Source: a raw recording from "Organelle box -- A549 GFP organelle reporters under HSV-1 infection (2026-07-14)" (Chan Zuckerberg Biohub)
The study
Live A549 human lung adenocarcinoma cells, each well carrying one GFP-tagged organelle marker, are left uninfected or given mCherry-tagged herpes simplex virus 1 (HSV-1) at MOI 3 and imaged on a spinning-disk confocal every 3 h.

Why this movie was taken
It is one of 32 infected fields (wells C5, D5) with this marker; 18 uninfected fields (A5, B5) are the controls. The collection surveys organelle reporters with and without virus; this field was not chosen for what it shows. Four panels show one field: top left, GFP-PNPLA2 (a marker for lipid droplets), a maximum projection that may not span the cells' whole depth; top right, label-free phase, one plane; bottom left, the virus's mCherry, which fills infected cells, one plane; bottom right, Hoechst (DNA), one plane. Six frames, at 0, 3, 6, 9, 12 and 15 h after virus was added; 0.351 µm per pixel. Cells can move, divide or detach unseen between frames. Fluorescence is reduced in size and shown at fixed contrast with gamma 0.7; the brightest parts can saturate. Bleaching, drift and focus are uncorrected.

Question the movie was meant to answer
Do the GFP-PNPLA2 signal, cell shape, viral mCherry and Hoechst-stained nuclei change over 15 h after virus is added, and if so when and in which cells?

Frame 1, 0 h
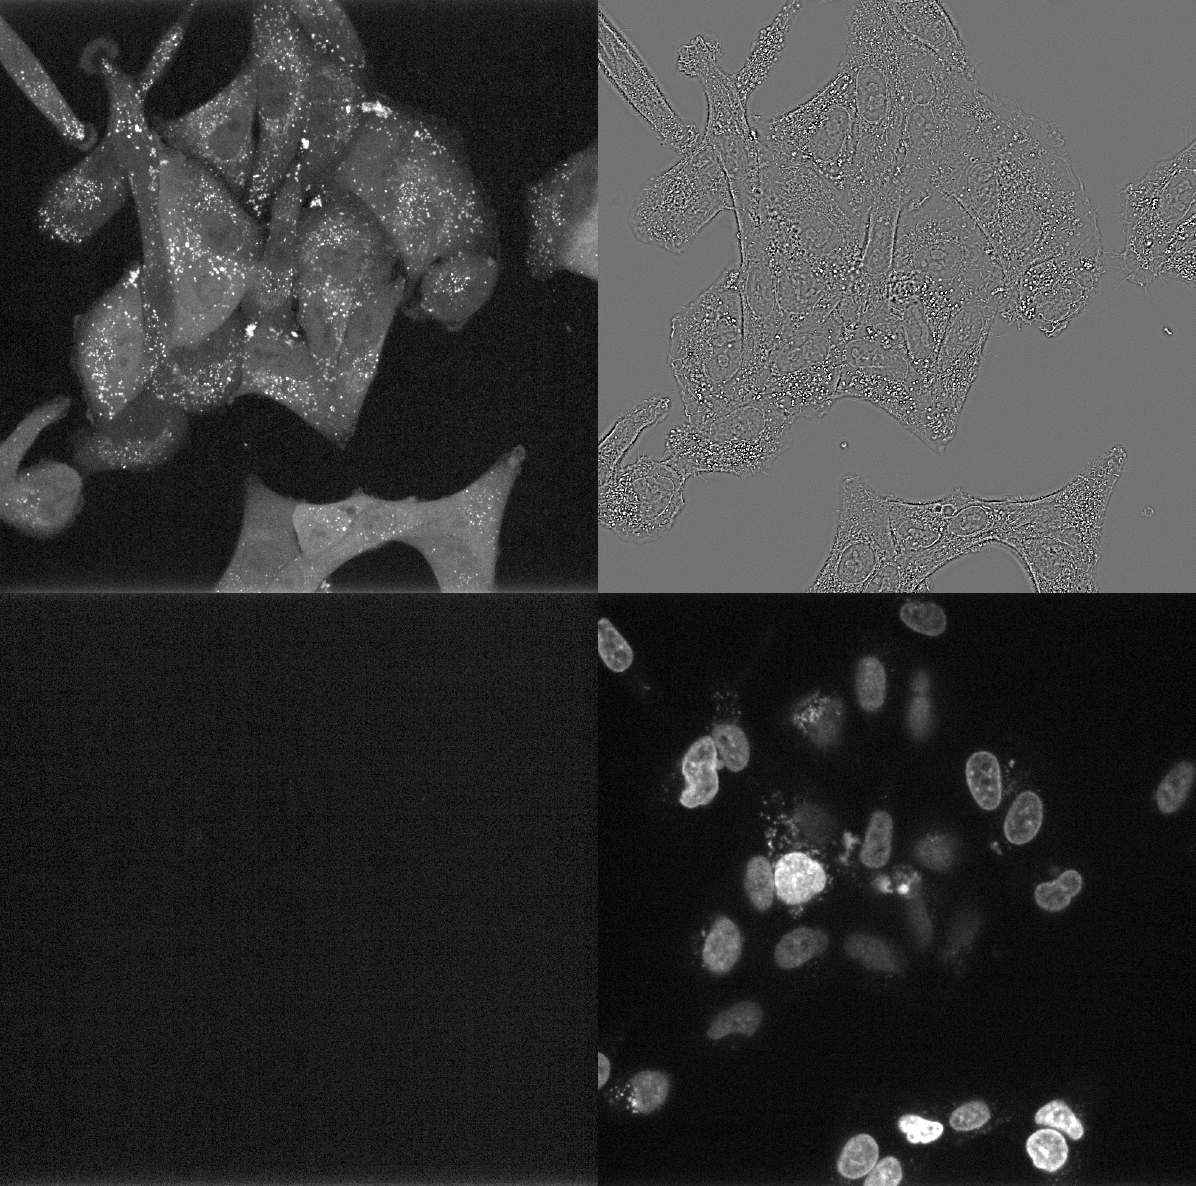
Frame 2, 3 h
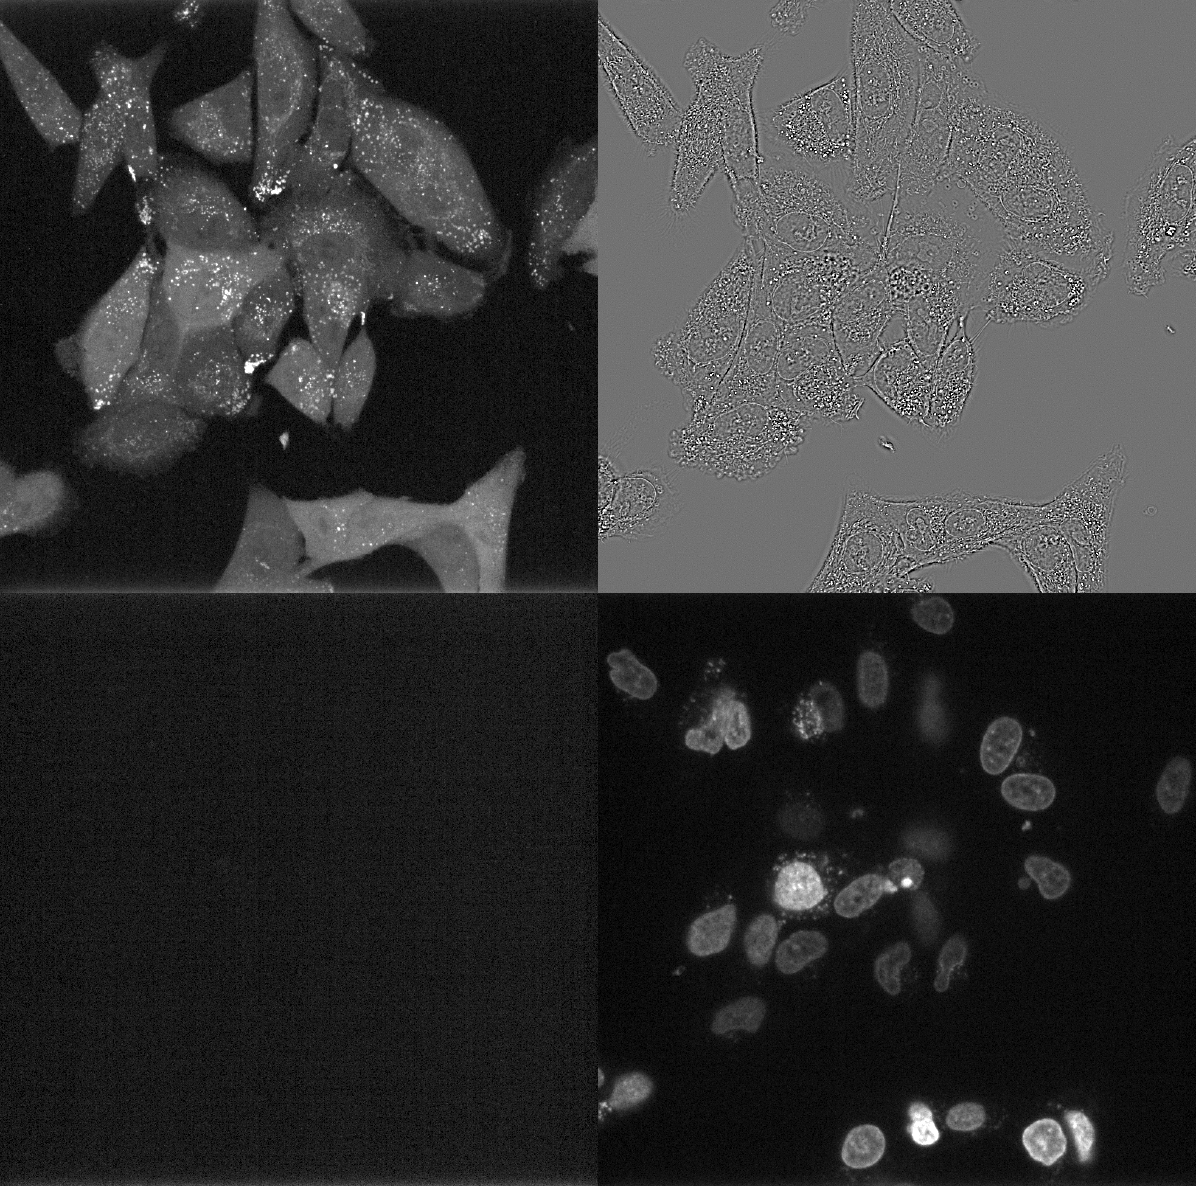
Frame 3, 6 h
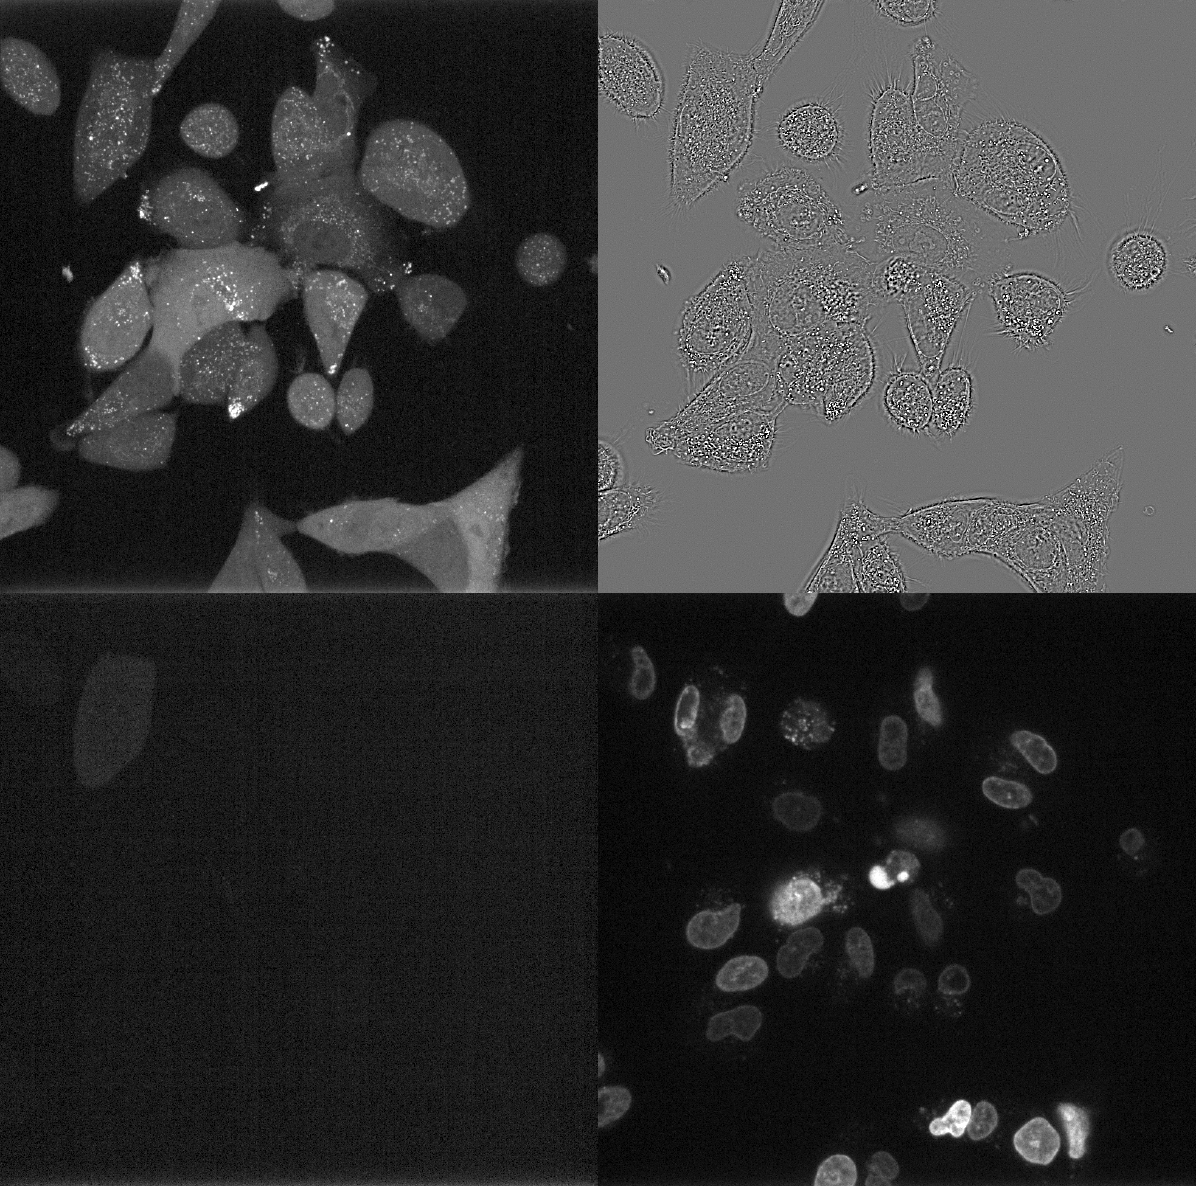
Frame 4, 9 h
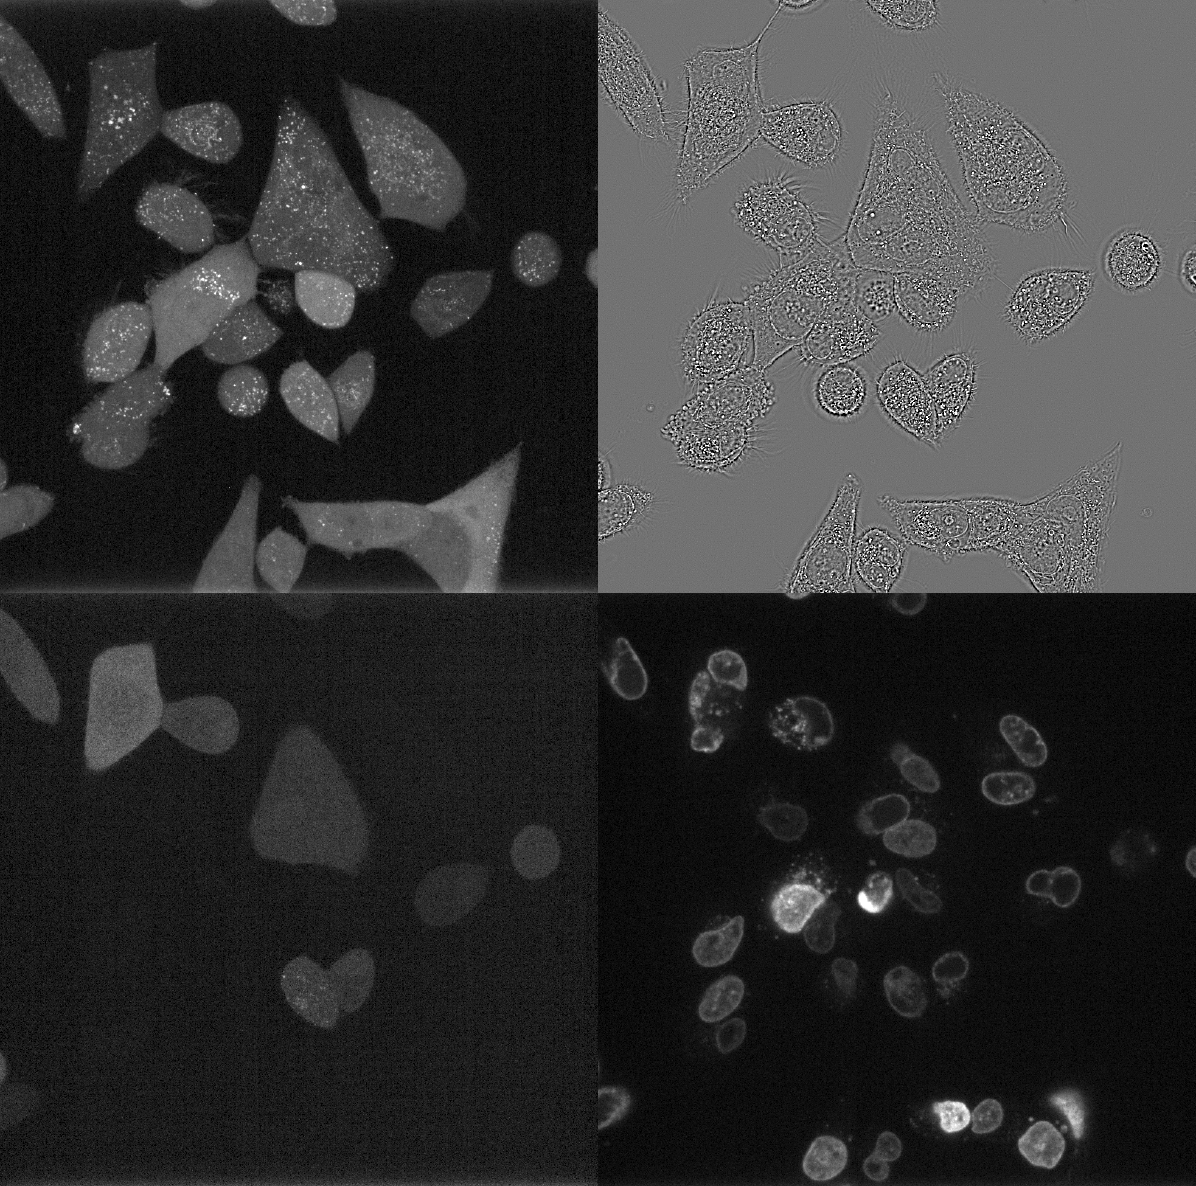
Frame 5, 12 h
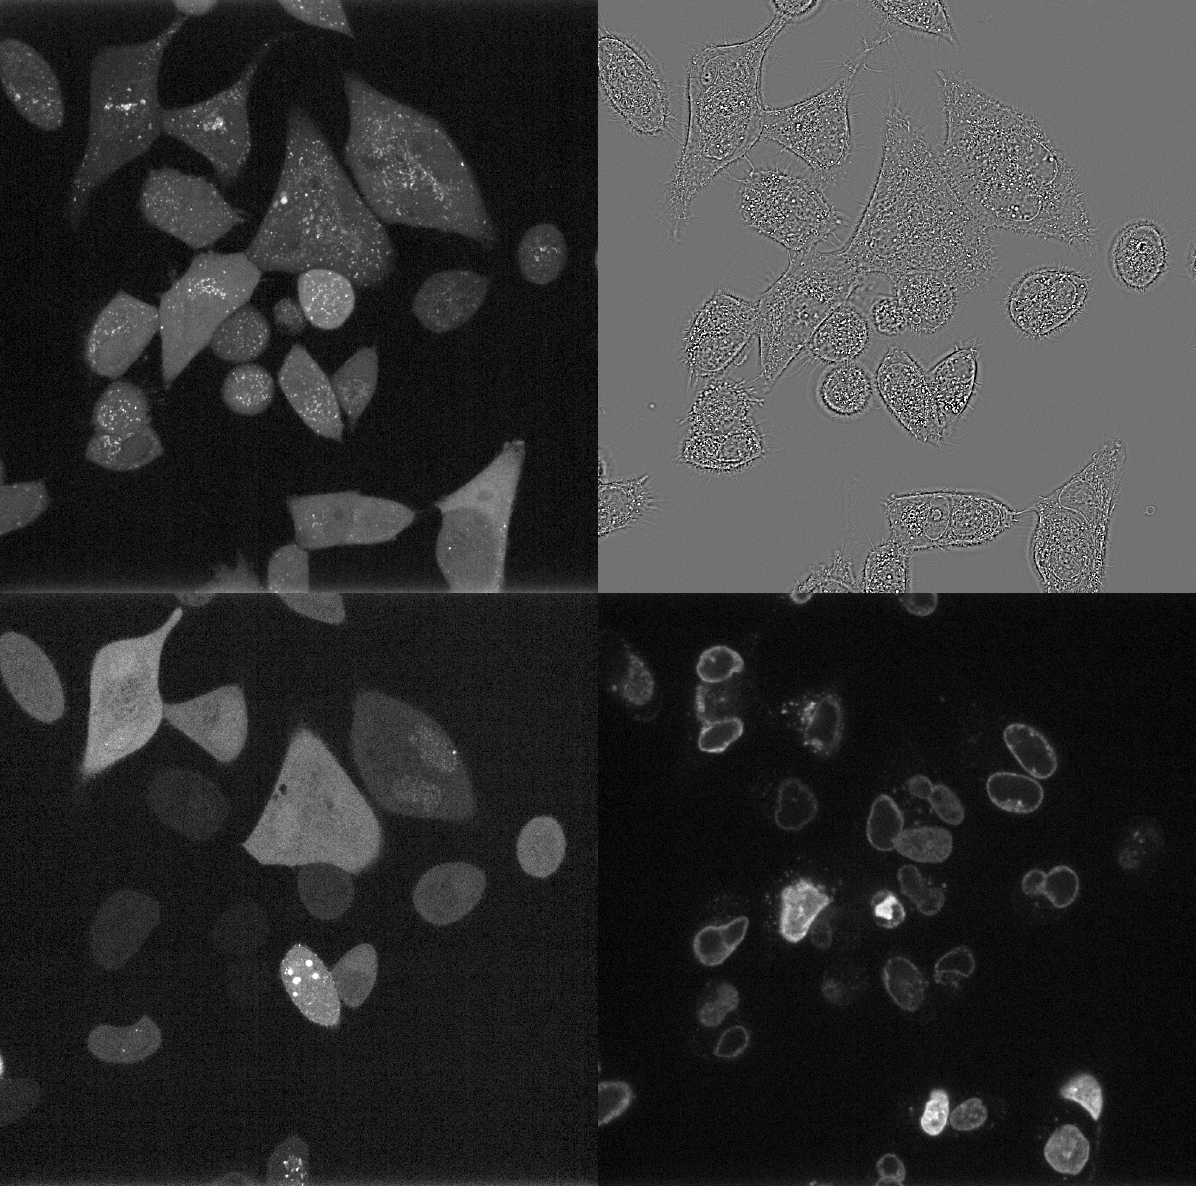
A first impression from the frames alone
Cells with a strong diffuse GFP-PNPLA2 pool stay virus-dark, while the strongest mCherry cells have a weak pool. Frames: the bridging group already has the stronger diffuse PNPLA2 pool at 0 h, and the central island cell stands out for it by 6-9 h. The middle and right bridging cells and the central cell remain mCherry-dark with filled nuclei at 15 h. The multinucleated and triangular cells, the strongest expressors, have dim diffuse PNPLA2. The notes linked the dark cells to bright Hoechst but not to reporter level. Inference: high PNPLA2 could change lipid supply or signalling and limit infection; a cell state such as size, ploidy or transgene activity could raise both signals; or viral host shutoff could lower GFP in infected cells. The 0 h difference in the bridging group argues that shutoff is not the whole cause. A few cells in one field make this only a lead, and GFP is a projection sensitive to cell thickness.

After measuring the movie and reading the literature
Bright-reporter, virus-dark cells: not repeated in other fields
In one field a few neighbouring cells with a strong diffuse GFP-PNPLA2 signal never light up with virus, but in three other infected fields bright-reporter nuclei stayed dark no more often (6 of 25) than the rest (10 of 43).

The proposed cause, PNPLA2 level limiting infection, could not be tested directly, because no other marker or PNPLA2 manipulation was available. The test that could be run, repetition in other fields, came out against it: in three more infected fields 6 of 25 bright-GFP nuclei stayed virus-dark, against 10 of 43 of the rest.

The reader's cells are mostly described correctly. At 0 h the four bridging nuclei rank 1, 2, 3 and 7 of 33 for diffuse GFP and the central nucleus 5; all five are at background mCherry at 15 h, while the triangular and multinucleated cells exceed 500 units. The upper-right cell is only mid-ranking. Within this field a cell at the 88th GFP percentile ends among the brightest virus cells, and two others turn moderately positive. Leaving out the bottom group removes the prospective relation. Those dark nuclei are neighbours, and they also carry very bright Hoechst: ranks 1, 2, 3, 4 and 8.

Across the three other fields, GFP does not predict 15 h mCherry: pooled rho 0.12 from 0 h and 0.01 from 6 h, with intervals spanning zero. One field gave -0.34 from 6 h, not significant. Tracking across 3 h gaps makes errors, including among bright cells, so a modest effect remains possible. The same tracks do show that 6 h Hoechst is negatively related to later mCherry (-0.43 outside the main field, p=0.001). From 0 h that relation is unclear outside the main field (-0.30, p=0.053), and in the main field it depends on the same few dark cells. It is a lead, not a result.

Late GFP and mCherry are negatively related when the other fields are pooled (-0.34). Strong mCherry cells keep 0.69 of their 6 h GFP, dark cells 0.86; controls also decline. Host shutoff is known but is inferred here.

GFP is a projection and the other channels are single planes, so overlap, rounding and focus can shift single cells; nuclear and ring GFP agree on the null elsewhere, but thickness was not measured.

The best account is a coincidence in a few adjacent cells, sharpened by GFP loss; whether cell state, exposure or ancestry links them is untested. The nearest paper opened followed 400 tagged proteins in HSV-1-infected cells and found small negative relations for most, with cell-cycle markers the outliers; later cell-cycle position goes with lower viral expression. Nothing new is established beyond that. The record has no paper, and I found none on PNPLA2 level and HSV-1 outcome.

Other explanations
1. High PNPLA2 restricts infection. About 4%. For: the named cells; bright dark or dim cells elsewhere (GFP 391 to mCherry 2, 259 to -6, 367 to 63). Against: no prospective relation in 3 fields; bright cells that become strongly infected (431 to 333 and 261 to 437 in field_D_5_3; 271 to 442 and 214 to 687 in field_D_5_8; 236 to 233 in field_C_5_13; 251 to 527 in the main field). Decisive tests (other GFP markers, knockdown, overexpression) could not be run.

2. GFP loss or shutoff alone. About 8%. It fits the late relation, not the 0 h ranks of the named cells. Per-field rho of GFP ratio versus mCherry: -0.22, -0.54, -0.27, -0.44, weakest in the main field.

3. Thickness, overlap or focal plane. About 8%. GFP is a maximum projection, so overlap and rounding can raise it; mCherry and Hoechst are single planes. Nuclear and ring GFP agree on the null in other fields (ring 0.00 and 0.05). A nucleus simply out of plane would lose both Hoechst and mCherry (inference), so it does not explain bright-Hoechst, dark-mCherry cells.

4. Cell state seen as Hoechst level, lowering infection generally. A version of the best explanation; supported from 6 h, unclear from 0 h outside the main field. The Hoechst range (55 to 811 at 0 h) exceeds twofold DNA content, so dye handling or plane must contribute (inference).

5. Neighbouring cells sharing low exposure or clonal origin. Not tested and not excluded.

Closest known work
Nearest: PMC5676043 (opened, passages). 400 YFP-tagged host proteins followed in single HSV-1-infected H1299 cells. Same: asks whether tagged-protein level at infection predicts viral reporter onset. Most proteins showed a repeatable small negative effect (under 20%); the outliers RFX7 and geminin are cell-cycle markers. Differs: cell line, larger numbers, denser sampling, no Hoechst brightness; my search for PNPLA2 in it returned no PNPLA2 passage. Left as new: nothing established here; an effect that small would lie below this test's resolution.

PMC6570482 (opened): viral gene expression falls with cell-cycle score in single cells; fibroblasts and RNA.

PMC10374626 (opened, passages): cell state predicts HSV-1 infection in HeLa, with A549 data. In contrast, G1 cells were less often infected and cell size did not correlate with viral expression.

PMC5571260 (opened, passages): 20 or 200 nM Hoechst 33342 did not significantly change HSV-1 reporter expression in HeLa, which argues against a simple dye effect at those doses; this dataset's dose is unknown.

PMC3187808 (opened, passages): says Hoechst dyes can enhance transgene expression; only a possible reason for a GFP-Hoechst link.

PMC7925104 (opened, one passage): HSV-1 host shutoff, relevant to GFP loss.

PMC7316345 (abstract only): ATGL is a host factor for hepatitis C assembly; different virus, opposite direction.

No paper on PNPLA2 level and HSV-1 outcome was found in these searches.

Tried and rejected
Not possible here: other GFP markers, PNPLA2 manipulation, the other 28 infected fields, 3D stacks for thickness.

Done: 
- Correlations per frame and field. At 15 h the other fields individually are -0.27, -0.29 and -0.28 (p 0.11 to 0.25), significant only when tracked nuclei are pooled. Dark versus positive GFP at 15 h differs in the main field (191 against 114, p=0.014) but not in the others (p=0.30, 1.0, 0.73). 
- Nearest-nucleus tracking. Image strips of the 12 brightest tracks outside the main field show about four mislinked or doubtful, so I added eye-matched pairs, chosen by hand and used as examples, not statistics. Mislinks can weaken a true GFP relation, and bright tracks were among those affected. 
- Edge and small nuclei removed, multinucleate duplicates merged, ring GFP, integrated Hoechst, permutation and bootstrap. 
- Nuclear area: no consistent relation. 
- GFP saturation at most 0.15% of the panel; Hoechst saturates in some of the brightest nuclei. 
- Gamma was inverted before measuring; fixed contrast still clips the extremes.

